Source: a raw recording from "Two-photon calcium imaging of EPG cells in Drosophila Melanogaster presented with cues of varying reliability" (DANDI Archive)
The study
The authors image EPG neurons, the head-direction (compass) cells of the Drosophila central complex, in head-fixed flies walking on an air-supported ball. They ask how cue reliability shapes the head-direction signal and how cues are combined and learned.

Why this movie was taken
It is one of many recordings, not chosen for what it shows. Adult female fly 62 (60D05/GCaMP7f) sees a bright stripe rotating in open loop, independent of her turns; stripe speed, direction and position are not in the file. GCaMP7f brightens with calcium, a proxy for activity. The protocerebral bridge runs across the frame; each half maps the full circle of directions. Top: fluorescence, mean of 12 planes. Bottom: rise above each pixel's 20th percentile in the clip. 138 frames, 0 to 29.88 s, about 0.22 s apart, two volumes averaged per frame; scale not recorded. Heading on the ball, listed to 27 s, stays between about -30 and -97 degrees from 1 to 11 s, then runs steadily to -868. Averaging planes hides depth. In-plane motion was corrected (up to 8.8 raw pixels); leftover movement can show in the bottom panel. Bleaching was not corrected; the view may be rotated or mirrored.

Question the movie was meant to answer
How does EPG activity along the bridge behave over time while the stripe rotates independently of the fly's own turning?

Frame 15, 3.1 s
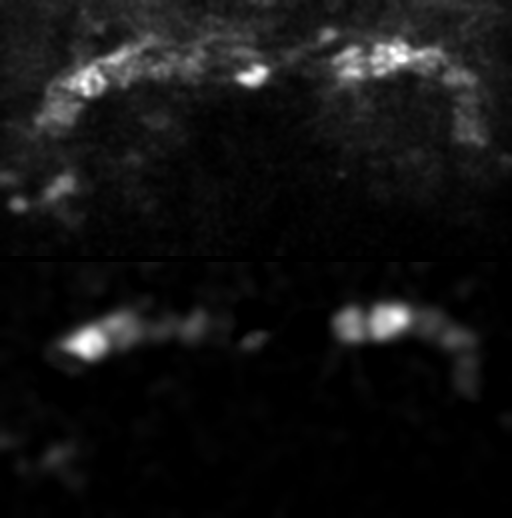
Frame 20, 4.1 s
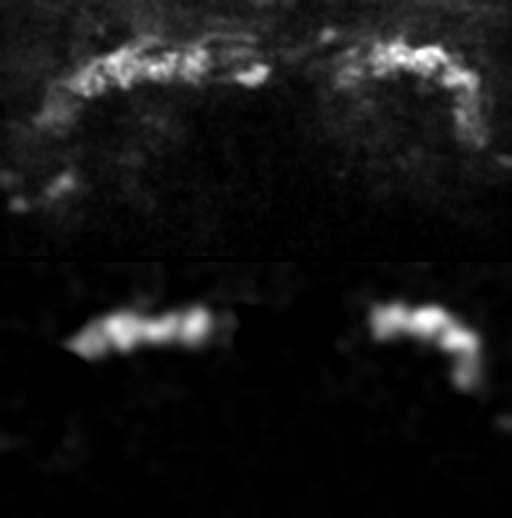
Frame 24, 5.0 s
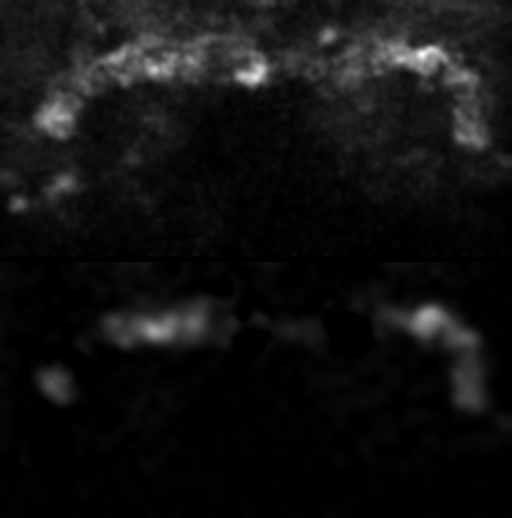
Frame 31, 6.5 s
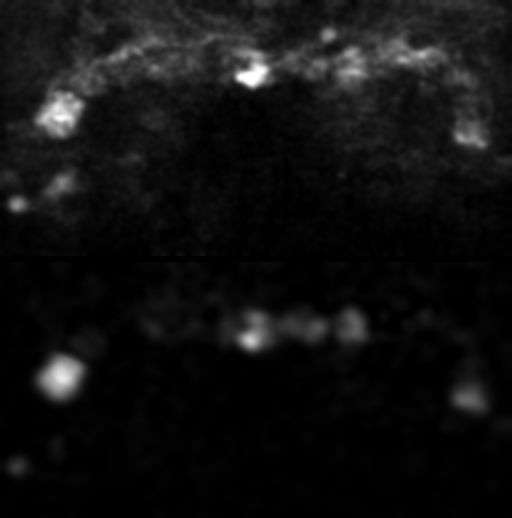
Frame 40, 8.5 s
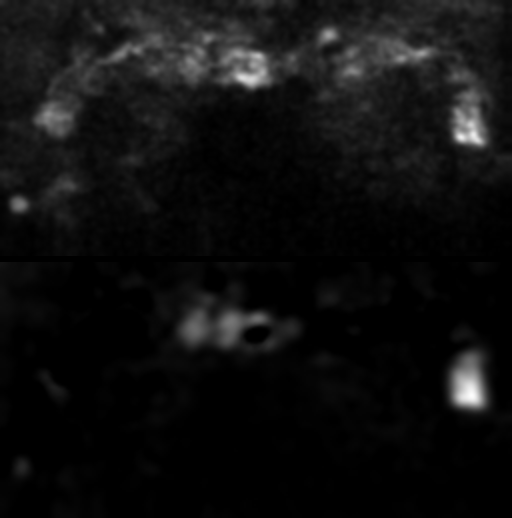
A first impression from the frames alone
The competing hill travels around the ring backward, opposite to the bump's slow forward creep. Seen: in each of five rounds weaker activity appears first at the outer end opposite the opening bump and beside the midline in the other half (2.2-2.4, 7.4-8.5, 13.7-14.4, about 18.8-20.3, 25.7 s). It next occupies the third glomerulus from the midline in one half and a wider stretch of that outer arm in the other (3.1-3.7, 9.2-9.6, 15.0-15.5, 20.9-21.2, 26.4-26.6 s), and then the middle of both arms (about 4.6, 10.3, 16.4, 22.2, 27.7 s). In both halves this is motion in the sense the notes called backward. The bump itself creeps forward between rounds. The notes treated each rival as a separate distant direction 'ahead' or 'behind'; one input circling backward every 5.9 s would link most of them. Inference: this is the stripe's drive sweeping the ring against self-motion, and mergers happen when it passes the bump. Convergence of two hills could mimic part of the motion, but not the early start at the far outer end.

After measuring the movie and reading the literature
A second compass hill circles at stripe speed
In one fly's compass, a second patch of activity follows a backward 5.8-second clock that fits all five rounds of the movie, probably driven by the rotating stripe, while the stronger patch sits elsewhere and creeps the other way.

The stripe's position is not in the file, so the test that would prove the cause cannot be run; the reversal test in the same fly is only half passed. What follows is one fly, one trial.

Fly compass neurons usually hold one hill of activity, repeated in each half of the protocerebral bridge. The first reader saw a weaker hill travelling backward. I matched both halves into one ring; two hills describe the frames far better than one. Followed without assumptions, the rival moves backward in 4 of 5 rounds; round 4 is undecided. If one hill must keep constant speed while the other is free, 62 deg/s backward is best of all speeds and both directions. Leaving out each round in turn, the other four choose this same speed and phase in 5 of 5 cases, and phases fitted round by round agree (R 0.98). Of three nulls that keep motion within blocks, two are passed (p 0.004, 0.012) and one narrowly missed (0.068). The left half alone ranks it third, the right half first. So the observation holds, as a clock that is visible about two thirds of the time.

The driver is probably the stripe. The paper used fixed speeds including 60 deg/s, and the same test finds near-nominal speeds in 3 of 4 other open-loop movies, two forward and one backward. In this fly's other trial, activity runs forward at 0.53 Hz after 17 s but not earlier, and the fixed-speed fit misses it. The one closed-loop movie has no such rotation.

Competition with self-motion is not shown. The main hill creeps in the direction expected from her turning, but also while heading is nearly flat, and turning speed does not predict its velocity. Three of five rounds show a merger where the clock crosses the main hill. The jump that follows is seen; its cause is untested.

The strongest rival, a 30 deg/s forward stripe carrying the main hill, explains more of the whole pattern and its 11.8-s repeat, but fails the round-by-round tests.

Averaging 12 planes cannot create motion along the bridge, and averaging two volumes (0.22 s) cannot create hills lasting over a second. Slow calcium decay could prolong overlap. Residual motion is under one pixel. The five-round excerpt limits statistics: the 5.8-s and 11-s components are hard to separate.

Visual cues moving the compass bump is established, and this experiment is in the nearest paper, PMC12321575 (Extended Data Fig. 7, not visible to me). It fits one bump per frame and mentions no second hill in the passages I read. What is left as new is modest: a circling second hill beside an oppositely creeping one. Brief double hills occur in the other movies too.

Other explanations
1) Stripe at 30 deg/s forward, the main hill being its response: about 12%. For: +31 explains most whole-pattern variance (0.26); the pattern repeats better at 11.8 s (r 0.61) than at 5.7 s (0.28). Against: its phase differs between rounds (R 0.56); it is never chosen first in 5 leave-one-round-out fits; it leaves the backward hill with no driver.
2) Convergence of hills without a steady circling input: about 6%. For: p = 0.068 in one of three motion-preserving nulls; visible speeds in four rounds are below the clock. Against: the other nulls, 5 of 5 leave-out fits, R 0.98.
3) Calcium lag: slow GCaMP7f decay could leave an old hill glowing after a jump and make two hills seem simultaneous. It can explain part of the overlap (longest run 1.5 s), but not a second hill that brightens while the first is still bright (2.2-4.1 s, 13.5-15.5 s).
4) Brain motion or baseline subtraction: under 2% (the hill is in the top panel too).
5) Wrong glomerulus order: under 5%. Neighbours correlate 0.69-0.95 except at the unmeasured gap and L8-R3 (0.37); the right half alone, in anatomical order, agrees.

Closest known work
Nearest opened: PMC12321575 (passages). Same: these data, EPG bridge imaging, open-loop stripe, competition between cues. Differs: one bump fitted per frame, no second hill in the passages read. Left as new: in one fly, a second hill on a steady backward clock beside a main hill creeping the other way.
PMC5440168 (opened, passages): EPG bumps in both bridge halves, self-motion updating, cue jumps can reset the bump; no continuous conflict in the passages read.
PMC11365315 (opened, passages): ring-attractor model with averaging at small conflict and winner-take-all at large; static cues, no data like these.
PMC12724720 (opened by keyword): visual-to-compass plasticity; nothing on rotating open-loop cues found.
PMC8865642 (abstract only): path integration against landmarks in humans.
PMC4704792 not available. From memory, unchecked: two-site optogenetic bump competition, Kim et al. 2017.

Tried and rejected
- Single population vector spectrum: forward and backward peaks of similar size, no decision possible with two hills.
- Rotating-template variance favours +31 deg/s.
- Turning speed as driver of the main hill: R2 0.09.
- NMF segmentation merged neighbours; regions placed by hand.
- rec_15982041: fixed-speed fit never isolates 190 deg/s, even after 17 s.
- Smooth tracking of the main hill swaps onto the rival at 7-9 s, so the velocity regression is weak evidence either way.
- 'Two hills coexist for seconds', in my first draft: longest run is 1.5 s; withdrawn.
- 'Stripe-speed rotation in 4 of 4 other open-loop movies', in my first draft: narrowed to 3 of 4.

